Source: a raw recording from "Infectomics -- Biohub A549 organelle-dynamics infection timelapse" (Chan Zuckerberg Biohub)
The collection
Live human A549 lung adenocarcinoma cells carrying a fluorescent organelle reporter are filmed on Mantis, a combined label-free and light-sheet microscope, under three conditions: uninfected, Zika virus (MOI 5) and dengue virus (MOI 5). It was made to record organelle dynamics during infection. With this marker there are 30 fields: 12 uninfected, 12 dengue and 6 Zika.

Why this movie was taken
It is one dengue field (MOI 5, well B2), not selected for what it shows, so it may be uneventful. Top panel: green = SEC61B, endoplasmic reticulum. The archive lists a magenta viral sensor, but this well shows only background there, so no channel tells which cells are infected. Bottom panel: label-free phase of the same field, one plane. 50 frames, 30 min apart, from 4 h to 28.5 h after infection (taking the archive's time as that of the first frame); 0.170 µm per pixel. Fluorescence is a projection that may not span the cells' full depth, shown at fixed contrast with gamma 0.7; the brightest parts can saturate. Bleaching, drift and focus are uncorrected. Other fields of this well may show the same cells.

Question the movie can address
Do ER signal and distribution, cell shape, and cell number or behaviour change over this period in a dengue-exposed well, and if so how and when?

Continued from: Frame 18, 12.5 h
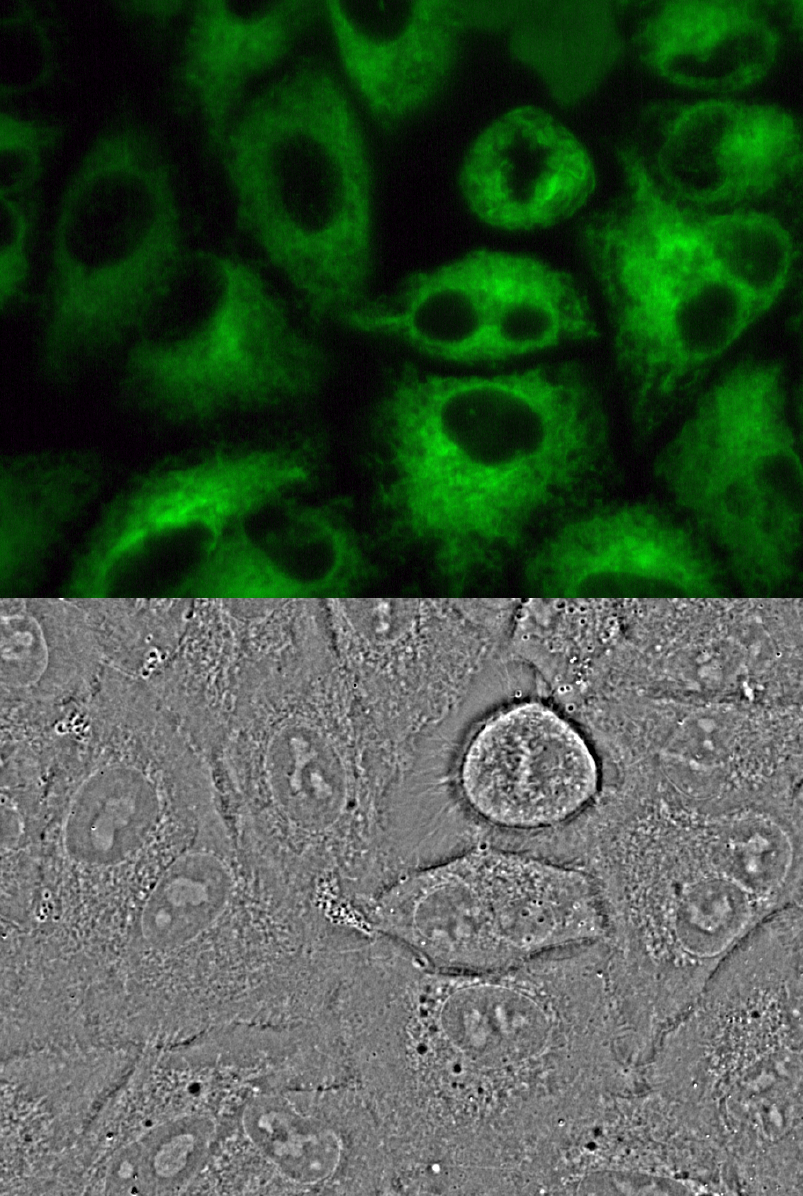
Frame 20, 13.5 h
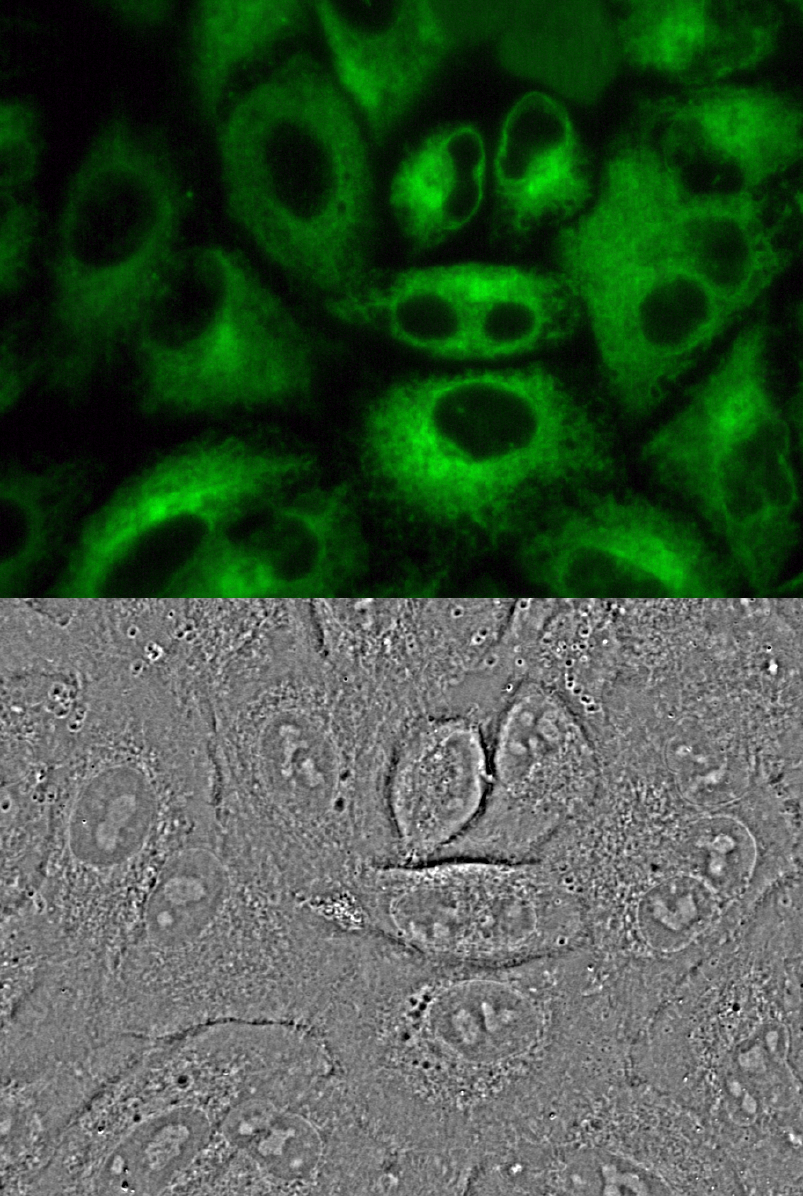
The cell above the spindle-shaped cell has completed division, confirming the metaphase reading. By 13.0 h its two daughters are separate, lying on either side of the former chromosome plate, with small irregular nuclear spaces. By 13.5 h sharp SEC61B-labelled rims surround larger nuclei, as expected when ER membranes have sealed around chromatin and import swells the nucleus. The nuclei again face the division plane, with most ER on their outer sides. Recovery is uneven: the daughter nearer the spindle cell's tail stays thick in phase, while its sister is flatter with visible nucleoli.

The paired-nucleus neighbour and both its nuclei shift toward the daughters, probably by migrating into space freed by mitotic rounding. Its dense ER beside the nuclei, which surrounds a dimmer pocket at 13.0 h (perhaps the Golgi-centrosome region), becomes a smooth, even field by 13.5 h. A changed focal depth could explain this, so it is not evidence of a viral ER mass. The spindle cell remains binucleate.

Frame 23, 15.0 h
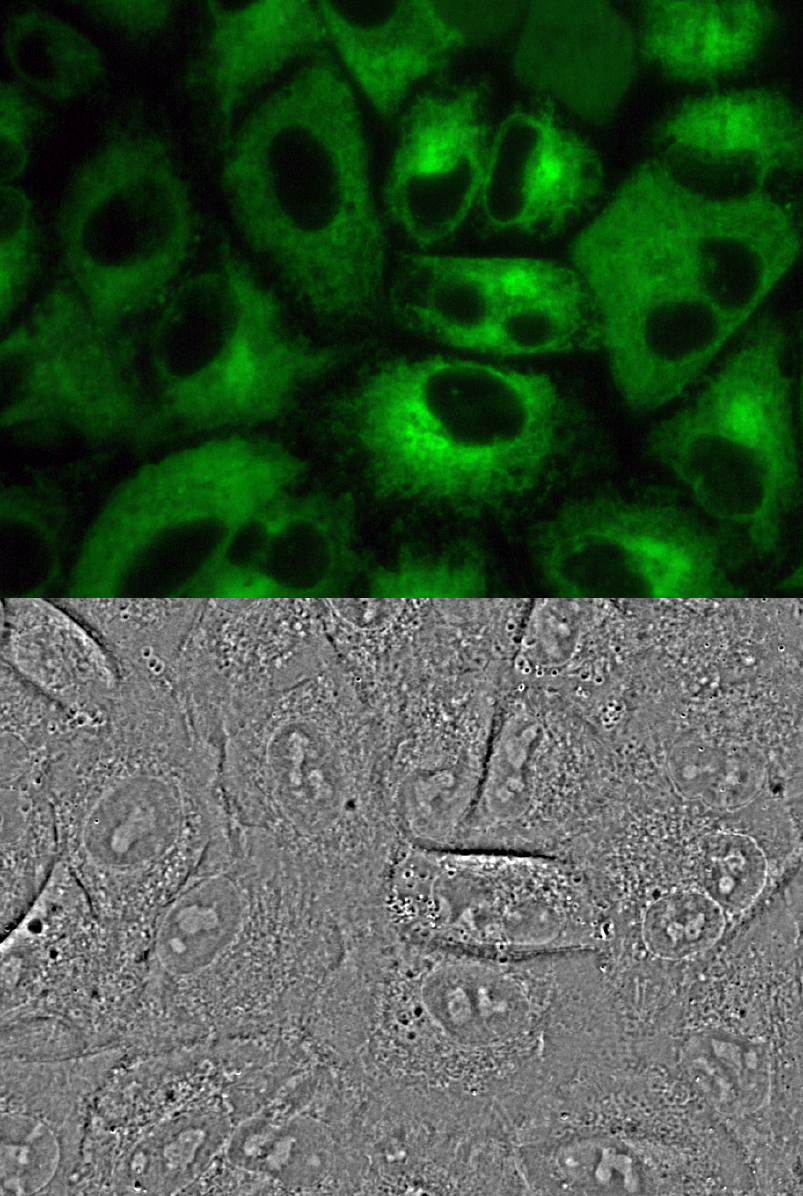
The two newest daughters flatten and reorganise as they re-enter interphase, while the spindle-shaped cell loses its tail. The thicker daughter catches up with its sister by 14.5 h, and a straight border forms between them. Its crescent nucleus becomes two-lobed, then broadens by 15.0 h, suggesting continued envelope expansion. The sister's nucleus turns parallel to the border.

The spindle cell's granule-filled tail contracts to a bright knot by 14.0 h and is absorbed by 14.5 h, leaving a blunt end packed with granules and vacuoles. Rear adhesions probably released under actomyosin tension.

ER organisation also shifts across the field. The spindle cell, its flanking neighbour, the lower right-edge cell, both newest daughters and the upper binucleate cell's daughters hold compact SEC61B densities beside their nuclei. Such densities have more than doubled since about 9 h, yet stay few in uninfected fields of the same age, so focus or an ordinary Golgi-centrosome region alone fits poorly. In other live dengue-infected cells, perinuclear ER signal climbs as viral protease activity appears from about 8 h (PMC9640912). Viral remodelling is therefore plausible, though unproven in any one cell; the paired-nucleus neighbour's ER stays smooth.

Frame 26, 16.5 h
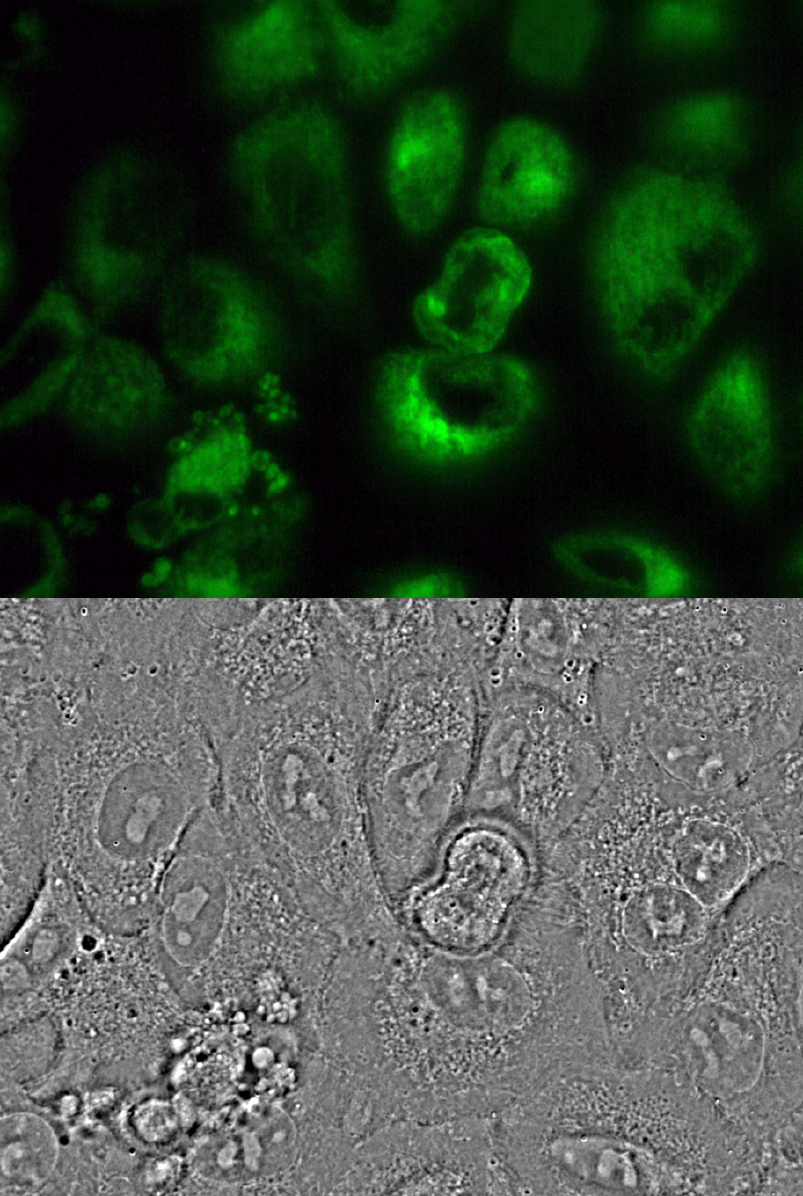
The binucleate spindle-shaped cell finally divides, while a cell near the lower left edge dies. The first keeps two sharp nuclear rims at 15.5 h. By 16.0 h it has rounded, and both nuclear spaces are small and ragged, with strands of SEC61B-labelled ER invading them, suggesting nuclear envelope breakdown. By 16.5 h it is waisted, with ER layered around one continuous cleared interior, probably late anaphase with furrowing. Its axis has swung steeply, so the division plane does not simply follow its earlier elongation. A shared spindle seems likely, though chromosomes are not resolved.

The lower-left cell is still spread at 16.0 h but half an hour later is a compact body surrounded by ER-containing blebs and fragments. This speed and form suggest apoptosis, probably with caspase-driven actomyosin contraction. Dengue, imaging stress and spontaneous death all remain possible; nuclear condensation is unconfirmed.

Peripheral ER fades elsewhere while phase outlines stay spread, again indicating a higher fluorescence plane.

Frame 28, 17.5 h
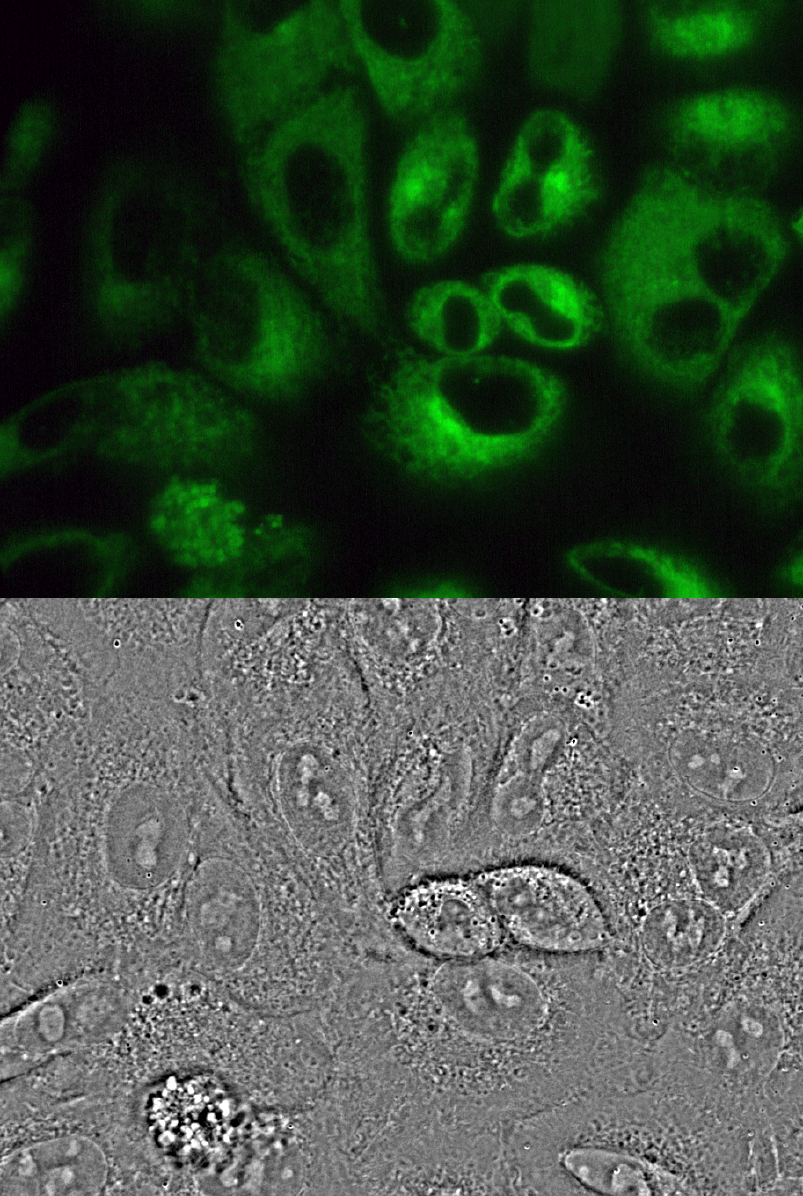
The binucleate spindle-shaped cell completes division and its two daughters begin rebuilding interphase nuclei. By 17.0 h they are separate round bodies, still touching, each with one small SEC61B-rimmed nuclear space. This supports a shared spindle that pooled both chromosome sets, as inferred for the upper binucleate cell; ploidy remains unmeasured. By 17.5 h both nuclei have enlarged, one a smooth oval and the other long and bent, probably reflecting uneven envelope expansion. The pair has swung flatter, and the bent-nucleus daughter tapers toward the paired-nucleus neighbour as it respreads.

The dying cell keeps its blebs and a detached cluster at 17.0 h, then becomes one compact, granular body with few fragments, consistent with late apoptosis. The missing pieces may have floated off or been engulfed.

One earlier daughter has a strongly two-lobed nucleus with dense ER at its waist, and the flanking cell keeps its one-sided ER density beside a reticular periphery. Both fit a Golgi-centrosome region; clearer nuclei elsewhere probably reflect a lower focal plane. Neither identifies infection.

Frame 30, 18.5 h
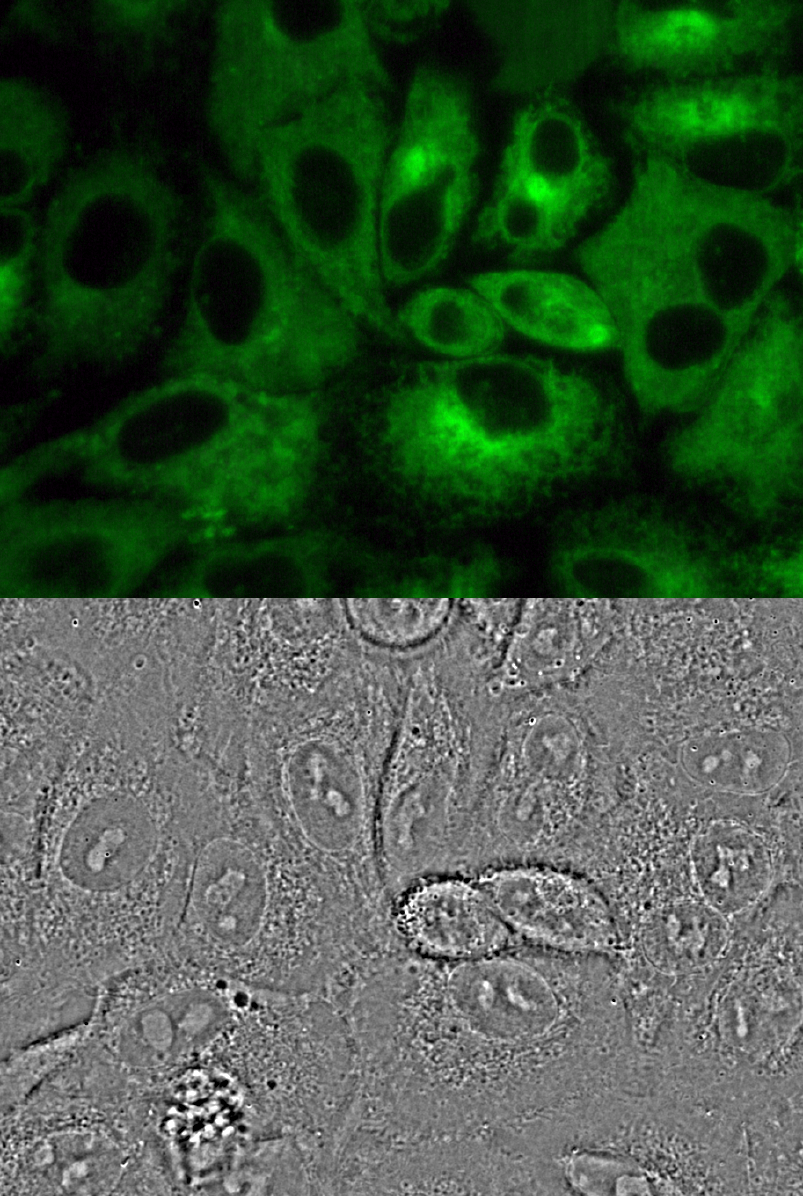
The lower-left cell moves its nucleus rapidly forward, carrying it about 17 µm in an hour from a thick rear into a broad ER-filled front. Vacuoles travel with it and the rear tapers, consistent with actomyosin contraction and microtubule-motor pulling.

At the upper edge, a cell withdraws its sides by 18.0 h and has rounded by 18.5 h, probably entering mitosis, although most of it lies out of view. The binucleate spindle cell's daughters stay thick and in contact, so their respreading is slow. One shows two nuclear profiles at 18.0 h, probably lobes of its bent nucleus cut by the focal plane. Their nuclear spaces look smaller at 18.5 h, probably because the fluorescence plane is lower, which also clips the lower right-edge cell beneath its nucleus and reveals peripheral ER elsewhere.

One earlier daughter now shows two ER-rimmed nuclear profiles with dense ER between them, either a pinched nucleus or separated lobes. Its sister's remain joined. The dead cell shrinks in phase and leaves only ER specks, perhaps through degradation or lying above focus. The flanking cell's one-sided ER density persists and becomes slightly more compact, without itself identifying infection.

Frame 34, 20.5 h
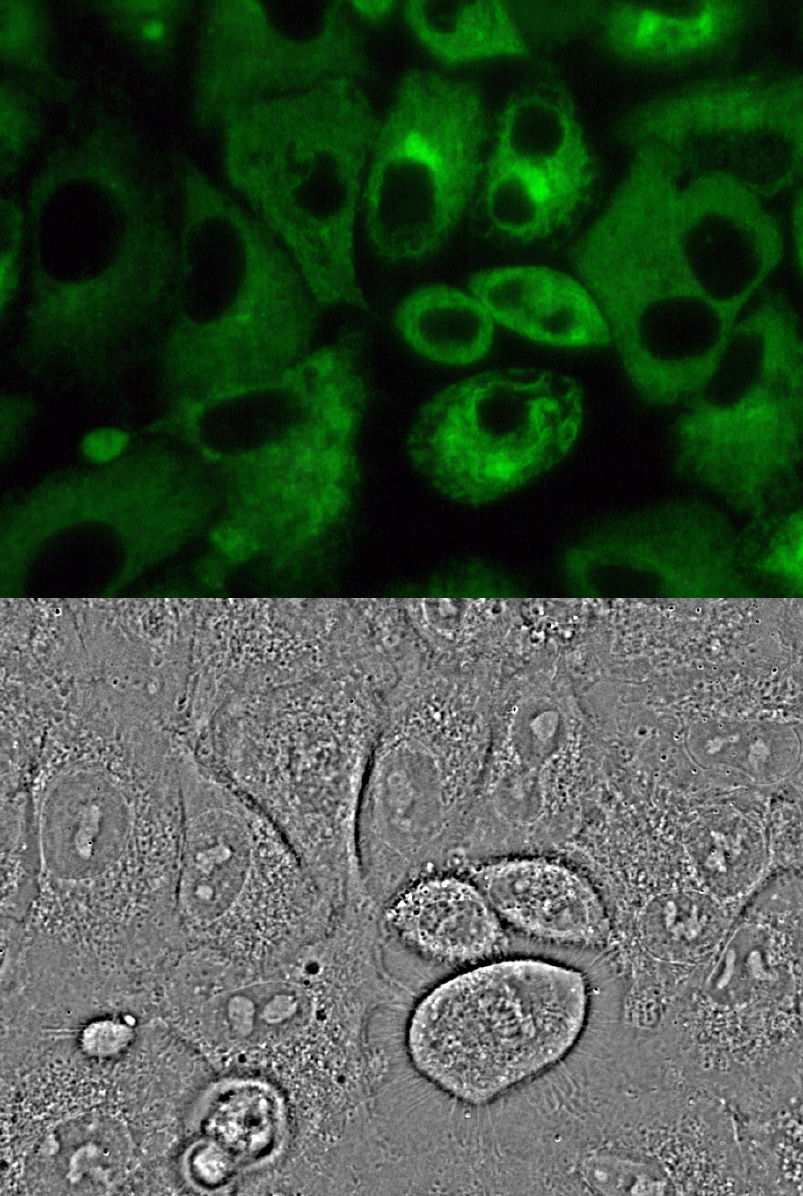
The flanking cell rounds abruptly between 20.0 and 20.5 h, probably entering mitosis, soon after its juxtanuclear ER is most compact. At 19.0–19.5 h that density reaches about 2.7 times the cell's median SEC61B level, against about 2.2 at 18.0 h, and the earlier daughters and the upper binucleate cell's daughters hold similar foci. Uninfected fields show few at this age, favouring a dengue-linked shift, although the plane also changes. As the cell rounds over its retraction fibres, the density loosens into curved layers around a small, irregular clearing, but a bright remnant stays on the same side. That ER is therefore at least partly remodelable.

The cell above and to its left, still spread, loses its clear nucleoli and smooth nucleus by 20.5 h as ER enters the nuclear region, suggesting envelope breakdown before rounding. The upper-edge cell probably divided: two rounded bodies lie there by 19.5 h.

The migrating lower-left cell's rear rounds into a small, apparently anucleate, ER-containing fragment, possibly still tethered, as if contraction severed a stuck tail. The dead cell becomes a smoother body with a swollen bleb, suggesting secondary necrosis.

The binucleate cell's daughters remain unusually compact four hours after division.

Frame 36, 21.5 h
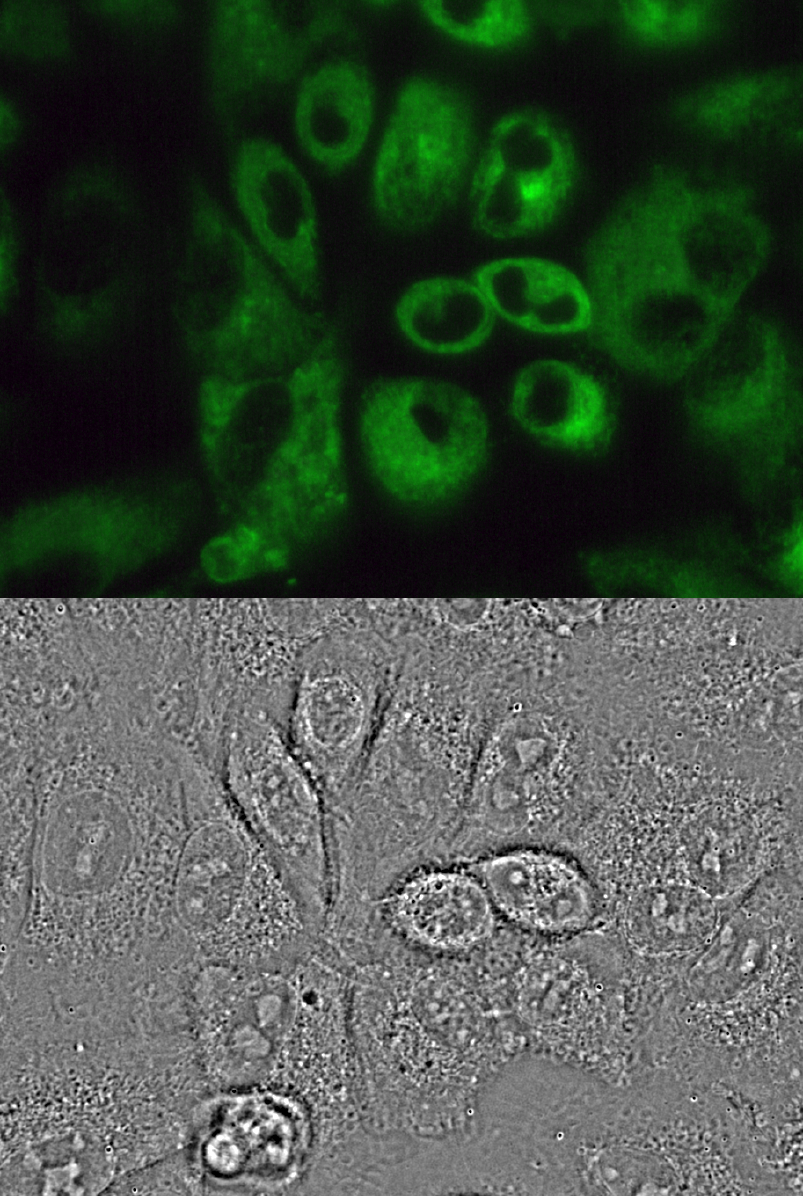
Both cells that looked ready to divide at 20.5 h have done so, confirming mitosis. The flanking cell has formed two daughters by 21.0 h, already spreading and almost flat in phase by 21.5 h. The one farther from the fragment-shedding cell is smaller; its ER is fairly even around the nucleus at 21.0 h, then dense by 21.5 h on the nuclear side away from its sister. A density therefore re-forms after mitosis has loosened the earlier one. Post-mitotic ER gathering around a repositioned centrosome would do this, and so would inherited viral membranes collecting there; the frames cannot separate them. The unequal sizes perhaps reflect an off-centre spindle, as the clearing was eccentric before division.

The upper-left cell is deeply furrowed at 21.0 h; half an hour later its daughters have ER-rimmed nuclei and are elongating.

The binucleate cell's daughters remain compact five hours on, so their slow spreading is cell-specific. The anucleate fragment flattens into a streak, then vanishes, perhaps reabsorbed through a surviving tether. The dead cell persists, one bleb ringed by SEC61B. Dim peripheral ER probably reflects focus.

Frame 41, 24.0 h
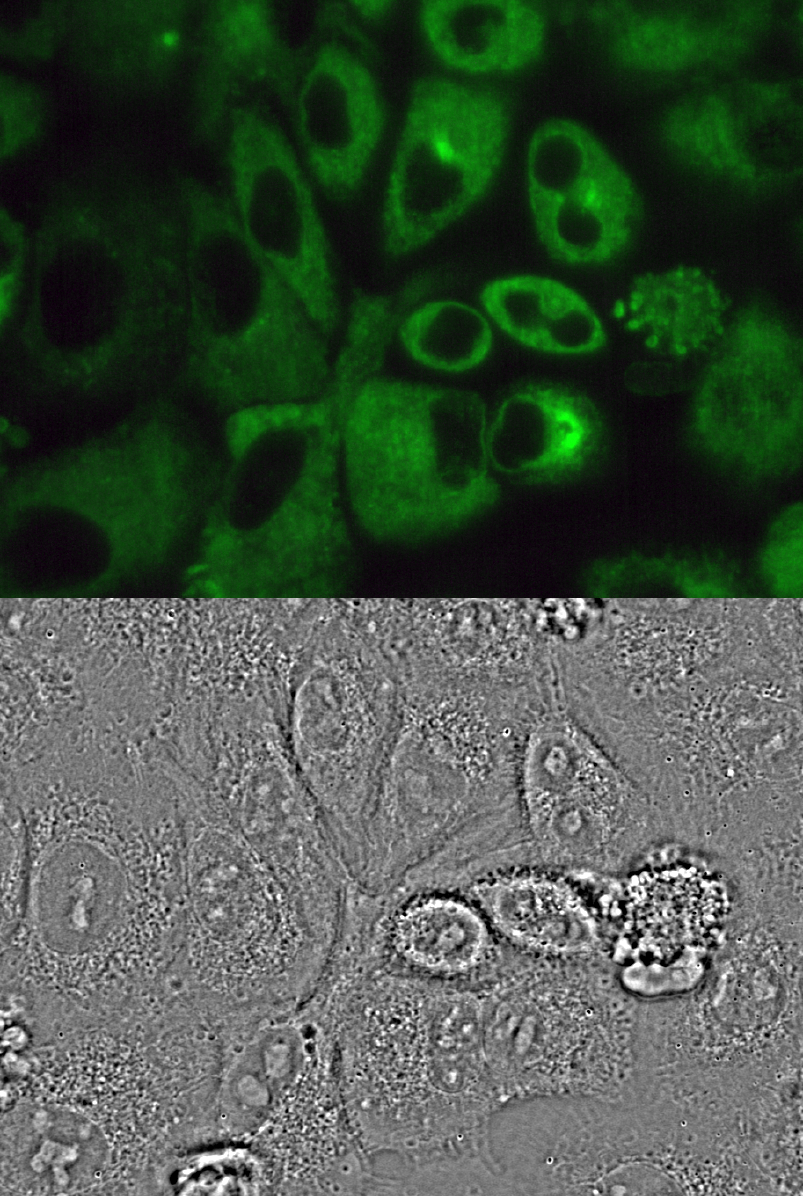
The binucleate right-hand neighbour, followed as the paired-nucleus cell, dies abruptly, most likely by apoptosis. It is still spread with intact nucleoli at 22.5 h; by 23.0 h ER-containing blebs surround it while two nuclear shadows remain. By 24.0 h it is a shrunken, beaded body with a smooth bleb almost empty of SEC61B, as if contraction had fragmented the ER and fluid had swelled the membrane. Its ER had stayed smooth since 13.5 h, so no visible ER mass immediately preceded death. Refractile bodies at the upper edge, evident by 23.5 h, and at the left edge by 24.0 h may be further dying cells. Dengue-induced death is likelier than imaging stress alone, because deaths begin near 23 h in other dengue fields while uninfected fields show no such onset; this cell's own infection is unproven.

The flanking cell's smaller daughter concentrates ER into a bright crescent beside its nucleus. A bright patch appears in one earlier daughter while its two-lobed sister's fades. This suggests reversible juxtanuclear remodelling, although focus contributes.

The upper-left daughters flatten, whereas the binucleate spindle cell's daughters remain compact after about seven hours.

